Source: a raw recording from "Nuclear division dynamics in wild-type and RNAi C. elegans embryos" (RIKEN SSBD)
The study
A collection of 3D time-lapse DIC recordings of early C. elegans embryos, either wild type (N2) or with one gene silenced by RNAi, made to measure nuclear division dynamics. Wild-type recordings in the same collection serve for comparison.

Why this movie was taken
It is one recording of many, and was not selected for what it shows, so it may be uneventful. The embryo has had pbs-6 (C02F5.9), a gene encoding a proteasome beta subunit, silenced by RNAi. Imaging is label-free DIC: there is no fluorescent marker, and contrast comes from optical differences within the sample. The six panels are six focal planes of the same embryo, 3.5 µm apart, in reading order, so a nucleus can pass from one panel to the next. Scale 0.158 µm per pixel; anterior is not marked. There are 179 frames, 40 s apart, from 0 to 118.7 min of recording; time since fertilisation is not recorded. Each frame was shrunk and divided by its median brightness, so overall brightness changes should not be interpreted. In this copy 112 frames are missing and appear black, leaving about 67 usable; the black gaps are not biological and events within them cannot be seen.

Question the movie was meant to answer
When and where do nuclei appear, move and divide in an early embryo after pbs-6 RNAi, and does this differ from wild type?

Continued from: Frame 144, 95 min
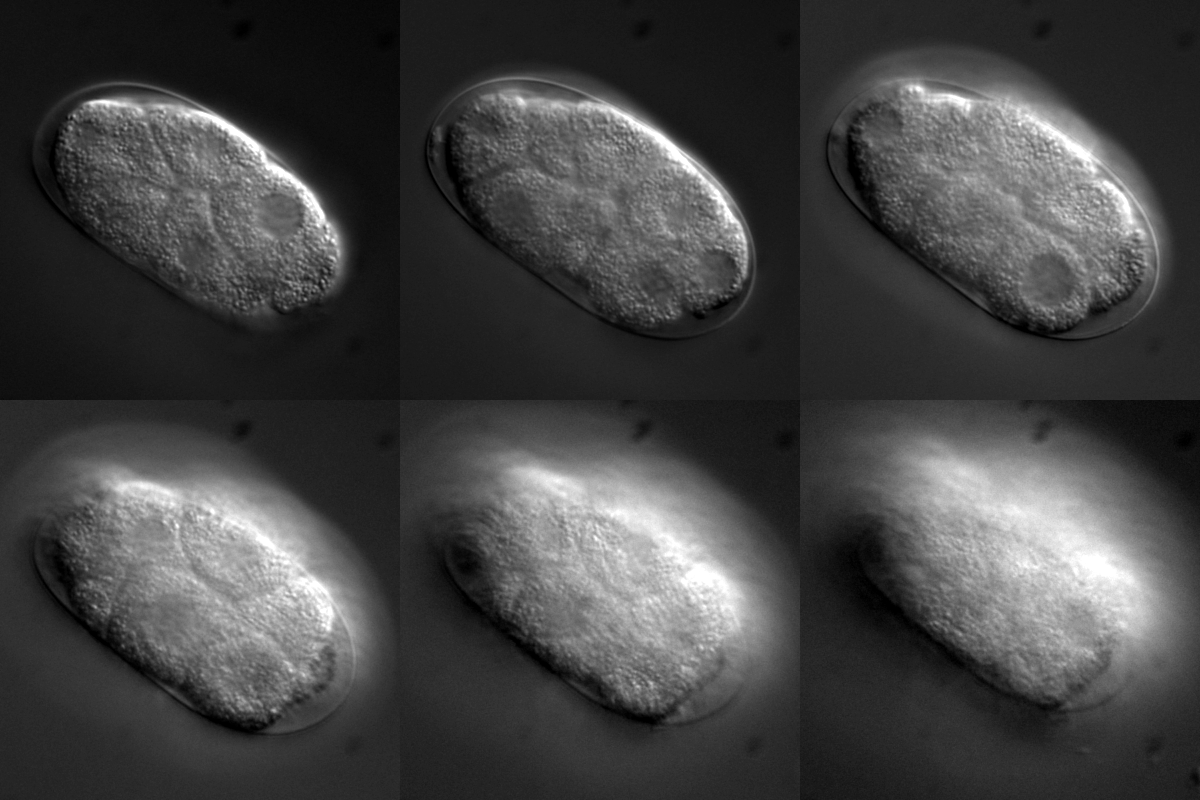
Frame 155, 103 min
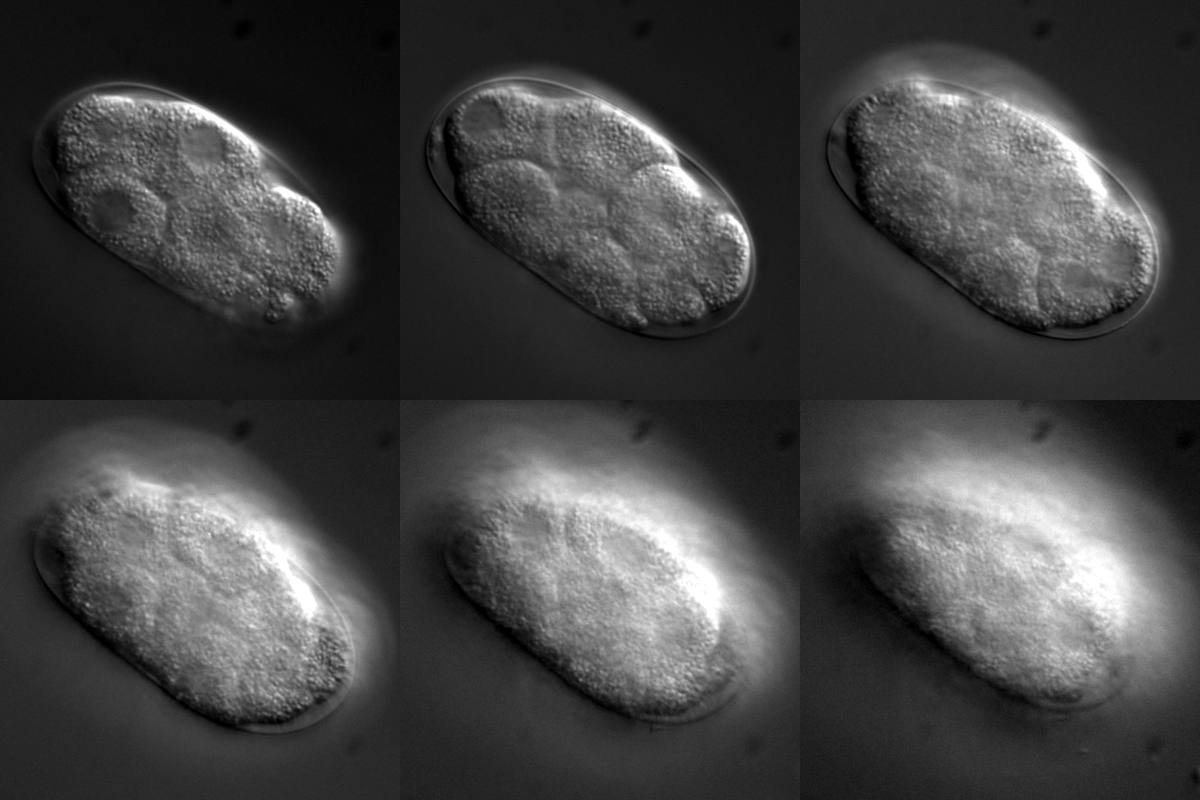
The gut precursor E has divided, and C has entered mitosis, while the AB descendants remain in interphase. E's nucleus is still sharp at 97 min but gone by 98. A dent deepens along the flank just ahead of E by 99 min, perhaps the furrow of MS, whose nucleus also disappears from its deep cell at 97 to 98 min. By 102 min a membrane splits E's former territory into two neighbouring cells, each with a clearing, probably Ea and Ep with re-forming nuclei. C's nucleus is sharp in a rounding cell at 99 min, softens by 101 min and is lost by 103 min. P3, at the pole, keeps its nucleus.

This fits the wild-type order, with MS and E close together and C next. A small posterior bulge is probably a bleb.

Several AB nuclei have become sharper in shallower planes, from growth or slight rolling. The embryo is probably at about fourteen cells and approaching fifteen. E entered mitosis about 65 min after the first furrow, against 46 min in wild-type recordings of this collection, so the endoderm lineage is slowed by about the same factor as the AB lineage.

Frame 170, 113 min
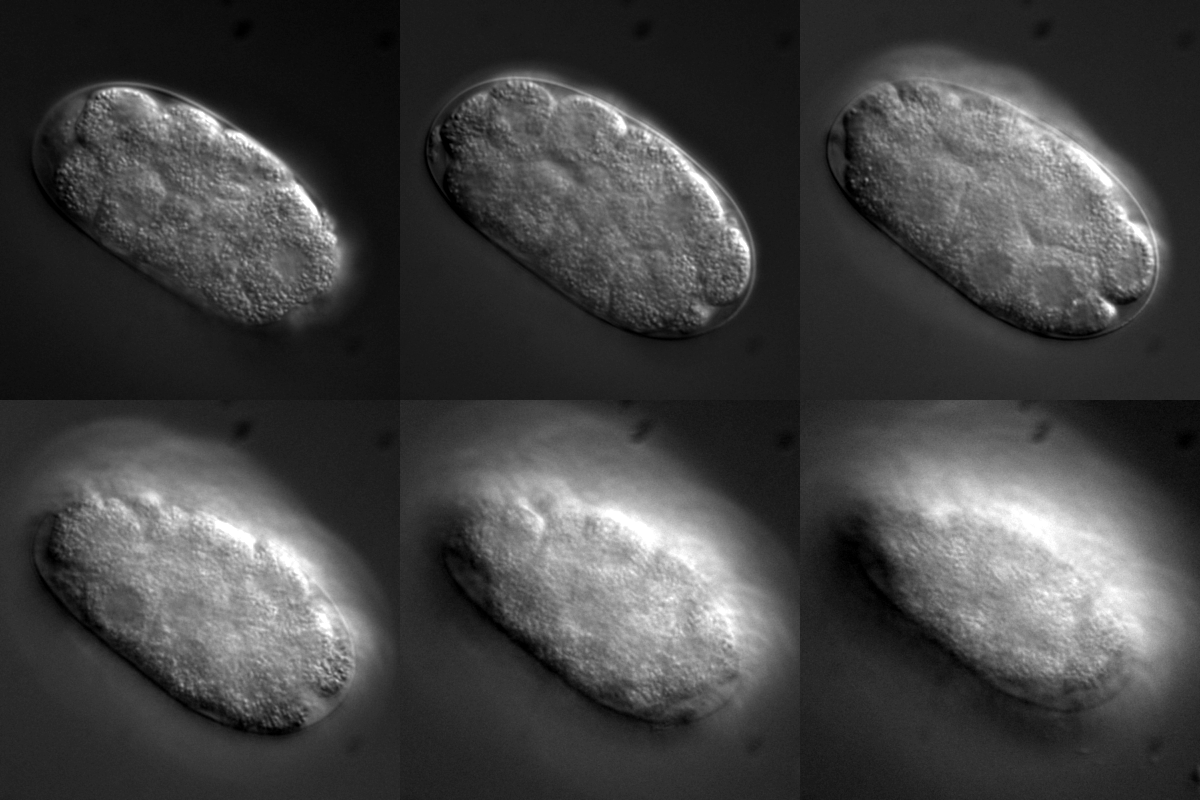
The AB descendants have probably gone through another mitosis, toward sixteen AB-derived cells and an embryo of about 24. C cleaves first: at 103 min a deep cleft divides its territory into two rounded cells. At 109 min two anterior AB cells still hold large nuclei, but AB cells are bulging apart, with a deep cleft on the shallow side and clearer partitions in deeper planes. By 113 min those nuclei are gone and smaller rounded cells scallop the anterior and flank. New, faint clearings are probably daughter nuclei, although I cannot count them all. This comes 20 to 25 min after the previous AB round, against 16 to 17 min in wild-type recordings of this collection.

Two distinct nuclei now lie side by side near the flank where E had been, probably Ea and Ep.

P3 has probably divided too. Its nucleus is sharp at 103 min, softer at 107 min and gone by 109 min, when a small lobe appears at its edge. By 113 min that lobe lies between the E daughters and a pole cell with a faint clearing, matching the places of P4 and D in wild type. Gastrulation, which begins around this stage in wild type, is not evident.

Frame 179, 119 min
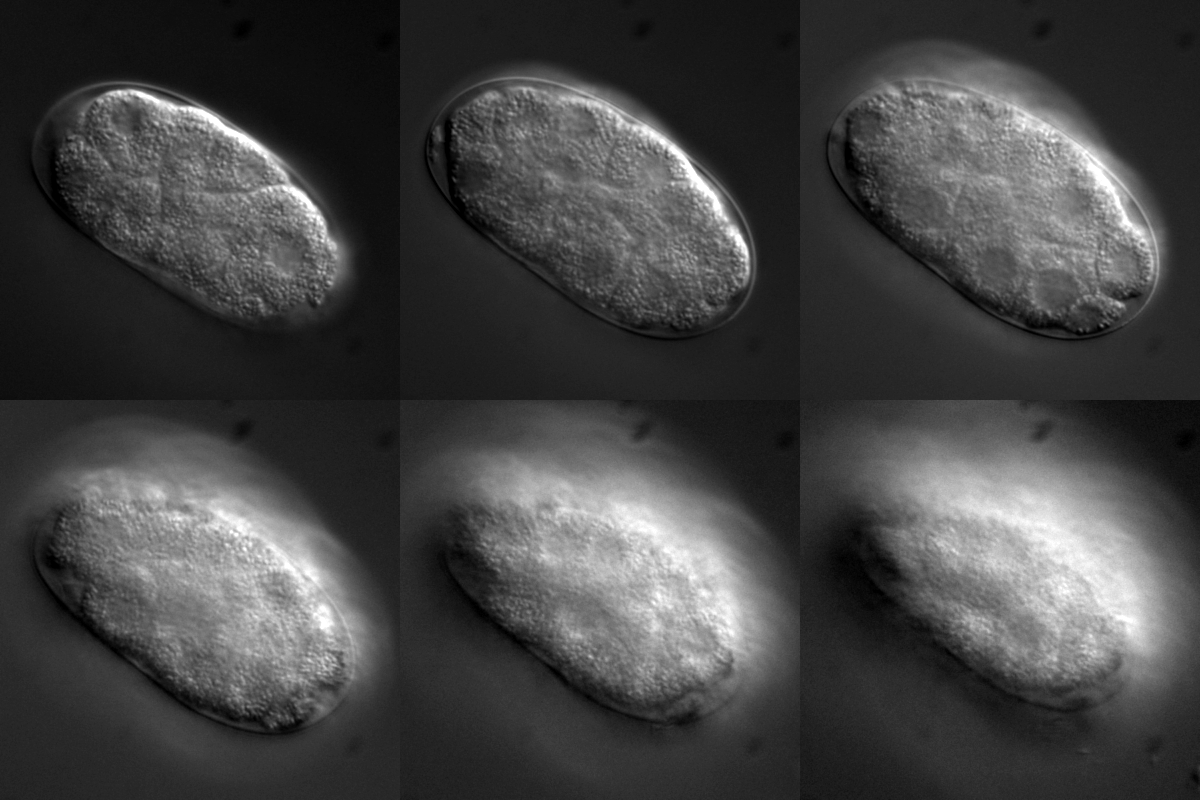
The AB descendants have left mitosis and settled into interphase, leaving an embryo of about 24 cells. The rounded AB cells that scalloped the anterior and flank at 113 min have flattened by 116 min, and straight boundaries with pale nuclear discs now show in the shallow planes. This supports the last AB round and suggests that cortical relaxation and adhesion followed, as after earlier divisions.

The probable Ea and Ep nuclei stay side by side near the flank, so gastrulation still cannot be seen. A probable C-derived nucleus remains distinct in the shallowest plane. The posterior pole cell shows a clear nucleus, and the small lobed cell between it and the E daughters persists, which supports P3 having divided into D and P4. Deep discs ahead of E, clear at 116 min, fade by 119 min; MS daughters entering mitosis or a depth shift could explain this.

No arrest has emerged, but the embryo has run late throughout: it reached this stage about 79 min after the first furrow, against about 57 min in wild-type recordings of this collection. Every lineage is slowed by a similar factor, so partial proteasome depletion or a cooler recording could both explain it.

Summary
The zygote divides asymmetrically, then its lineages cycle on separate clocks, in wild-type order but slowly. Pronuclei were visible by about 12 to 15 min, before pseudocleavage crossed the cell, and met at 24 min after the egg pronucleus accelerated to about 9 µm per minute. Elsewhere, actomyosin flow and PAR proteins set this polarity, while dynein and microtubules move pronuclei and spindles. First cleavage began at 32 min and produced a larger AB and smaller P1. AB was cleaving at 51 min, and P1 had divided by 55 min.

Nuclei then re-formed and grew, and both AB daughters lost theirs by 67 min, before EMS and P2. Further AB rounds followed around 89 and 113 min. P2 divided by 79 min, E by 102 min, C at 103 min and probably P3 around 109 to 113 min, leaving roughly 24 cells at 119 min. Cells rounded in mitosis and flattened afterwards, probably through cortical relaxation and adhesion. Repeated mitotic exit implies substantial remaining proteasome activity, although depletion itself was not measured.

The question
The movie answers this largely. Pronuclear appearance, meeting and centring are clear at 12 to 25 min, and first cleavage at 32 to 39 min. AB dividing before P1 is clear at 51 to 55 min, and the AB daughters leading P2 at 63 to 75 min. Later divisions are mostly inferred from lost nuclei and new boundaries, and individual fates become less certain.

The sequence and places match wild type, with no arrest, but the timing does not. Counted from the first furrow, AB cleaves at 18 min (wild-type recordings of this collection 13 to 14), the third AB round comes at 56 min (40 to 42), E enters mitosis at 65 min (46) and the fourth AB round comes at about 79 min (57). All are about 1.4 times longer. A second pbs-6 RNAi embryo is slower still, taking 23 to 30 min from first furrow to AB cleavage, which favours a real effect of the RNAi. Temperature is not recorded here, however; with a Q10 near 2.8 (PMC12394406), cooling by about 3 °C would slow division equally. Missing frames and only two RNAi embryos also limit the conclusion.

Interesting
1. The slowing is nearly uniform: AB, E and germline cycles all stretch by about the same factor, and order is kept. A block confined to mitotic exit should lengthen mitosis more than interphase. I am confident of the slowing in this embryo, less of its cause. Temperature-controlled siblings with a histone marker, timing each phase, and a proteasome activity reporter would decide.

2. New anterior bulges appeared by 73 min and were gone by 79 min, apart from a persistent polar body. These were probably cytokinetic blebs; small ones also occur in a wild-type recording at this division, so they need not reflect the RNAi. Myosin and membrane reporters would show whether pbs-6 RNAi makes blebbing more frequent.

3. P3 probably divided around 109 to 113 min, leaving a small presumed P4 between the E daughters and D. Confidence is moderate, because the cleavage fell in a gap and no nucleus was seen in the small cell. A P-granule marker would confirm P4, and show whether germline and somatic cycles are slowed equally.

